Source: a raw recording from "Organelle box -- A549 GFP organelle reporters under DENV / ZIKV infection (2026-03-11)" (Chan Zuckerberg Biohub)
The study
Live A549 human lung adenocarcinoma cells, each well carrying one GFP-tagged organelle marker, were imaged in 3D every 6 hours on a spinning-disk confocal, with Dengue virus, with Zika virus, or uninfected (two replicate wells). The collection allows organelle reporters to be compared across these conditions.

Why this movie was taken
It is one of 18 uninfected control fields for this marker (wells A1 and B1; this one is from B1), to set beside 9 Dengue and 9 Zika fields. It was not chosen for any event and may be uneventful. Left panel: GFP-tagged MAP1LC3B, a marker for autophagosomes, as a maximum projection that may not span the cells' whole depth, reduced in size, gamma 0.7, fixed contrast; the brightest parts can saturate. Right panel: label-free phase of the same field, one plane. Scale 0.353 µm per pixel. Only 4 frames, at 0, 6, 12 and 18 h after the first, so cells can move, divide or detach unseen between frames. Bleaching, drift and focus are not corrected. Predicted nucleus and membrane channels are not shown. Fields of one well may overlap and are not independent replicates.

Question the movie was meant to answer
Without virus, how do the cells and the amount and distribution of the MAP1LC3B signal look over 18 h, and does anything change?

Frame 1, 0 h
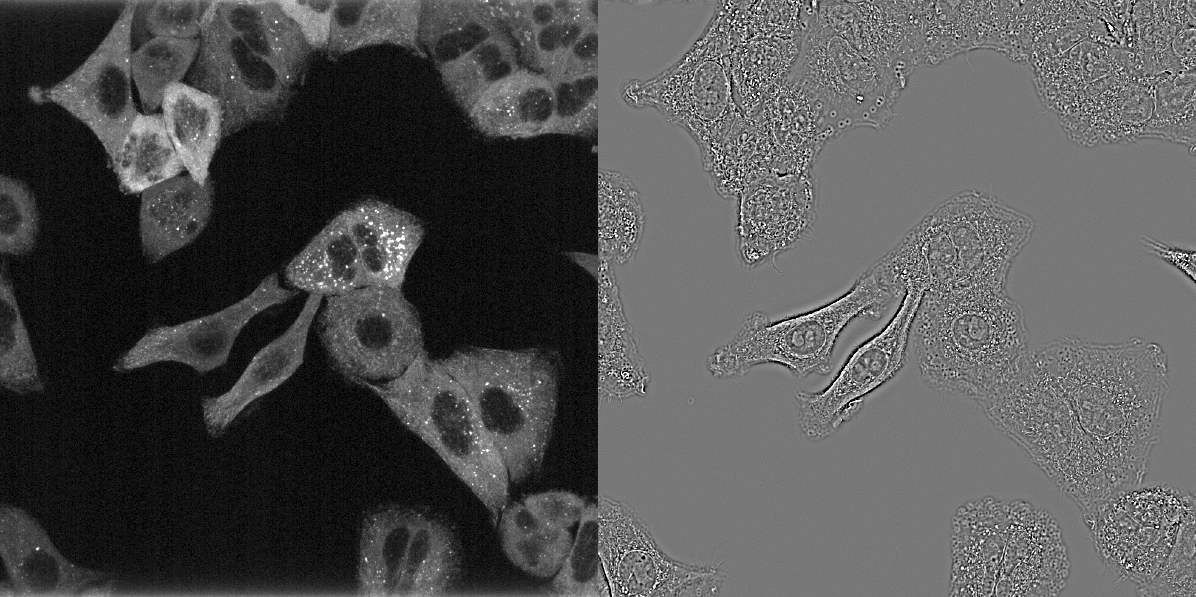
These A549 cells carry GFP-tagged MAP1LC3B, which normally cycles between two pools. Soluble LC3 spreads through the cytosol until the ATG conjugation machinery attaches it to phosphatidylethanolamine on a growing phagophore, concentrating it into a dot. The autophagosome then fuses with lysosomes, where cargo and inner-membrane LC3 are degraded and acid dims GFP. Dots therefore report a balance between formation and clearance: more of them can mean induced autophagy or blocked degradation. Flaviviruses are known to engage this pathway, so these uninfected cells set the baseline.

At the start, most LC3 is diffuse in the cytoplasm and the nuclei are mostly darker, with a few small puncta in many cells, consistent with low basal autophagy. The cells differ widely, though. In the central group, two nuclei lie side by side in a region packed with large bright puncta. A seam between them in phase and a step in diffuse LC3 suggest two abutting cells rather than one binucleate cell. Their puncta could be accumulated autophagosomes, LC3-positive late compartments or aggregates. At the upper island's edge, two adjoining cells have a high diffuse signal without matching puncta, while the dimmer cell beside them has some fine dots, so total LC3 (or cell thickness) and dot number vary separately. One of the bright cells contains rounded LC3-poor areas, possibly vacuoles. The cells form spread epithelial islands around open substrate, with two spindle-shaped cells extending into the gap, perhaps migrating.

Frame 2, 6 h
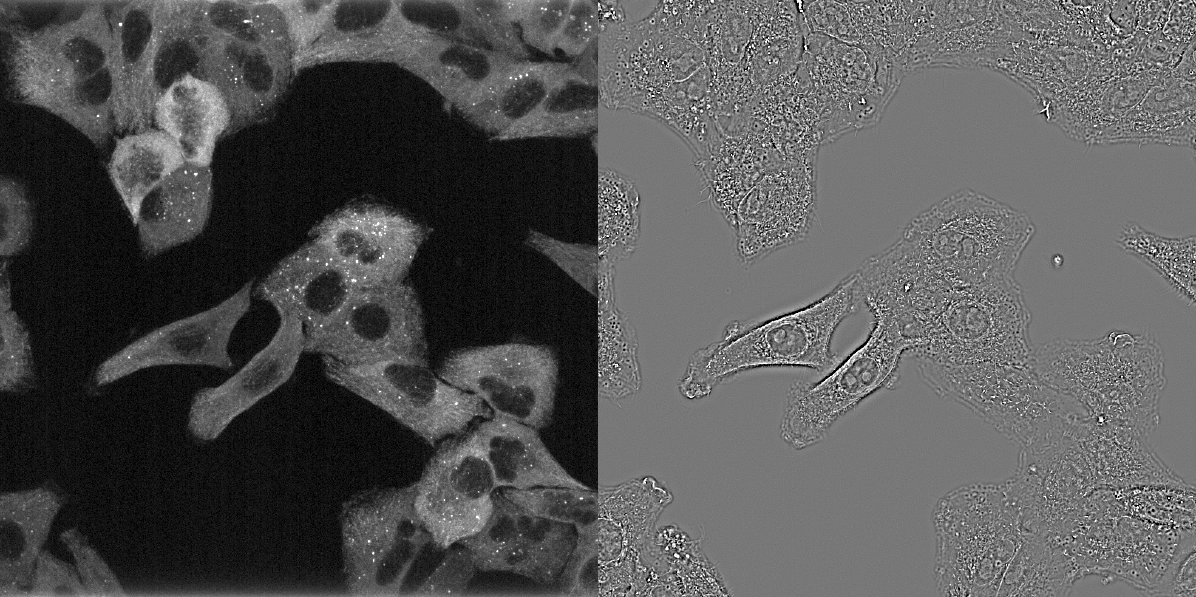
The clearest LC3 change is in the puncta-packed central pair, which now carries fewer bright dots (roughly 53 falling to 28) of about half the former mean area, while its diffuse signal stays strong. The loss is plainest in the brighter of the two cells. Bleaching alone would not selectively remove dots, so this probably reflects lysosomal clearance outpacing formation, or aggregates dispersing. Dots moving out of the projected depth could contribute, and one 6-hour step cannot measure flux. The two nuclei have moved apart with their own cytoplasm, which strengthens the reading of two cells.

Elsewhere, cells still hold mostly cytosolic LC3 with sparse dots, as expected for basal autophagy. The two high-LC3 neighbours remain bright, suggesting a persistent difference in expression or thickness, and the dimmer cell beside them shows one clear nucleus and a modest dot load like before. Meanwhile the islands rearrange: the lower group and the central chain, which touched only at a thin tip, now meet along a broad front, and the spindle-shaped cells have shifted while staying beside the central cells. Cells now cover about 46% of the field, up from 38%. This is uninfected epithelial motility, spreading and perhaps growth, without an obvious field-wide autophagy response.

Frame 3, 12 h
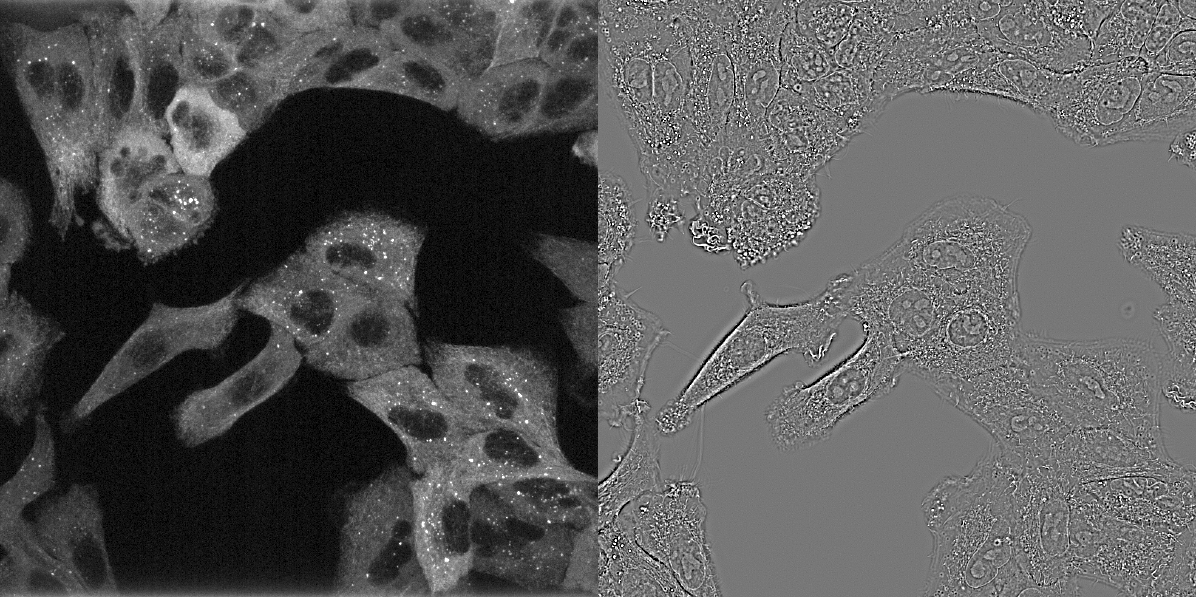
The dim cell at the upper island's edge has probably divided: where it showed one nucleus, two smaller nuclei now lie against each other with a curved seam between them. Together they occupy about the mother's footprint (near 570 µm²), and their outer margin is studded with small rounded protrusions. In other epithelial cells, daughters respread along retraction fibres into the mother's footprint [PMC7614879], so this margin could belong to respreading, although stress blebbing or a neighbour sliding in remains possible. No mitotic figure was caught.

Their LC3 bodies are now larger and brighter, with the biggest clustered in one cell. Autophagosome synthesis is repressed in mitosis and restored afterwards [PMC7138195], so the bodies could be formed after division or inherited unequally; aggregates or damaged endolysosomes are alternatives. The adjoining high-LC3 cell is only slightly dimmer and shows several rounded LC3-poor areas, either vacuoles or nuclear lobes. The third cell stays bright, so high LC3 alone does not predict dots.

Deeper in the same island, four nuclei meet around phase seams where two large ones lay at 6 h, suggesting further divisions. Dots are also more prominent in the lower-right group, whereas the spindle cells remain mostly diffuse. Even without virus, then, LC3 dots rise in individual cells as the islands rearrange and probably proliferate.

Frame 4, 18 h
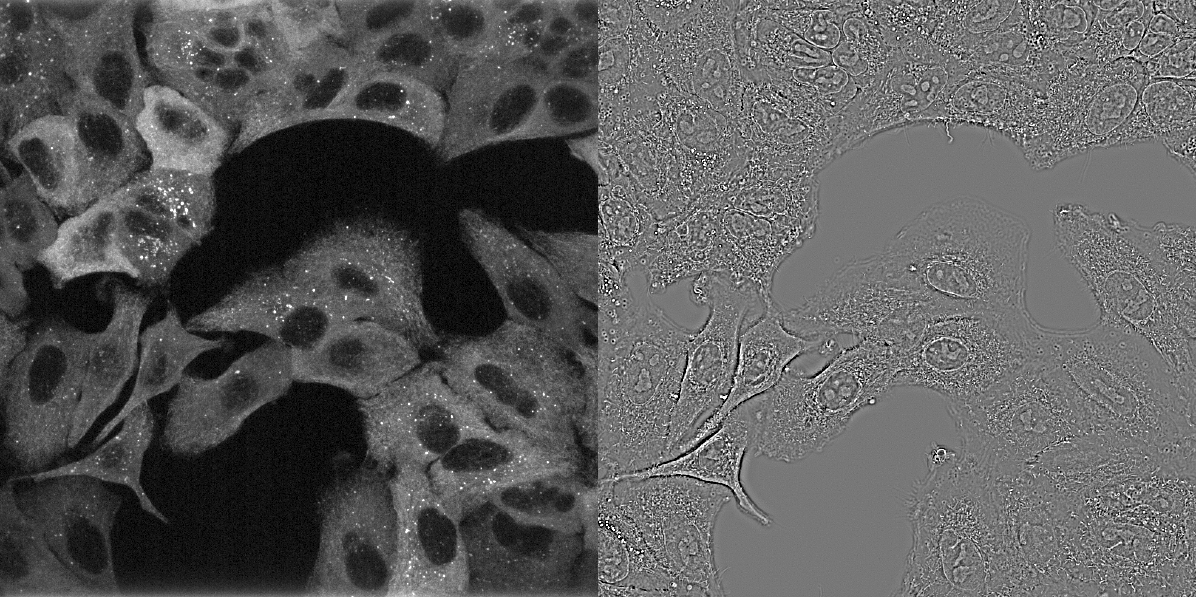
The probable daughters at the upper island's edge have spread, and their LC3 dot load has grown. Two nuclei now stand clearly apart across a phase seam, each beside its own group of bright LC3 bodies, which fits two cells better than a binucleate one. Their joint area has risen from about 580 to 970 µm² and their brightest dots have roughly doubled, so spreading alone does not explain the count, although flattening may make dots easier to see. Clustering near nuclei is where autophagosomes meet lysosomes in other cells, so slow clearance is plausible, but aggregates or damaged endolysosomes remain alternatives. The studded margin is mostly smooth, as expected if it belonged to respreading or to a reversible stress. The adjoining high-LC3 cell, if tracked correctly, is spread and lacks most of its rounded LC3-poor areas.

Deeper in the island the four nuclei persist as a rosette separated by phase seams, so these are probably neighbouring cells with lobed nuclei. The formerly packed central pair keeps losing bright dots, and the lower-right cells show fewer prominent dots than at 12 h, although focus may contribute. Spindle and multipolar cells now bridge the islands, and cells cover about 66% of the field. Uninfected LC3 thus stays mostly diffuse over 18 h, with strong cell-to-cell differences and fluctuating dots but no sustained field-wide increase.

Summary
LC3 cycles between a soluble cytosolic pool and a lipid-bound pool on autophagosomes, which lysosomes then clear, so the number of dots reflects formation minus clearance. At 0 h, most of these uninfected A549 cells hold diffuse LC3 with sparse dots, consistent with low basal autophagy. Two abutting central cells are packed with bright puncta; they lose about half of the brightest by 6 h and about two thirds by 18 h. A dim cell at the upper island's edge, with a modest number of small dots at 0 and 6 h, is replaced at 12 h by two abutting nuclei with a seam between them, most simply its daughters. They carry large LC3 bodies and a studded, blebby margin. By 18 h they have spread, the margin is mostly smooth and their bright dots have roughly doubled again. Deeper in that island two nuclei become four, probably by further divisions. Dots also become more prominent in the lower-right cells at 12 h and less so at 18 h. Meanwhile cell cover rises from about 38% to 66% of the field, and spindle and multipolar cells bridge the islands by 18 h. Which step of the LC3 cycle changed cannot be read from dots alone.

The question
Partly answered. Without virus, LC3 stays mostly diffuse with sparse dots in all four frames. Dot density per cell area shows no sustained rise (about 18, 14, 17 and 15 per 1000 µm²), and the typical diffuse level changes by only about 5%. Three other uninfected fields also show no sustained rise in dot density while their cell cover grows. What changes is individual cells: the central pair loses dots, the upper-edge cells gain them (6 to 18 h), and the lower-right dots fluctuate. A few cells keep much stronger diffuse LC3 than their neighbours. Automatic dot counts depend on threshold and focus, and bleaching and cell thickness limit any claim about total LC3. Frames 6 hours apart cannot measure flux or catch most divisions, and these few fields do not define the full control range.

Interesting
1. Dot load and diffuse LC3 vary separately: the dim cell's probable daughters gain large bodies while a bright neighbour stays largely diffuse. This could mean locally slow clearance, endolysosomal damage or reporter aggregation. I am confident of the pattern, not the cause. Test with tandem mCherry-GFP-LC3, bafilomycin, galectin-3, p62 and a lipidation-deficient LC3 mutant.

2. The dots rise in cells that have probably just divided. Autophagosome synthesis is repressed in mitosis and restored once division is complete [PMC7138195], so the rise could be recovery, or bodies inherited unequally; a brief stress at the margin is the main alternative. I have moderate confidence in the division, since no mitotic figure was caught, and low confidence in the link to LC3. Test with imaging every few minutes, a DNA label and early markers such as ATG13 or WIPI2.

3. The cluster of small nuclear profiles in the upper island at 18 h is probably a rosette of four neighbouring cells, some with lobed nuclei, because phase seams separate the nuclei at 12 and 18 h where two large nuclei lay before. A multinucleate cell is less likely here, although another uninfected field contains one that looks so. I have moderate confidence. Test with membrane, DNA and lamin labels in 3D and lineage tracking, asking whether new daughters carry more LC3 dots.

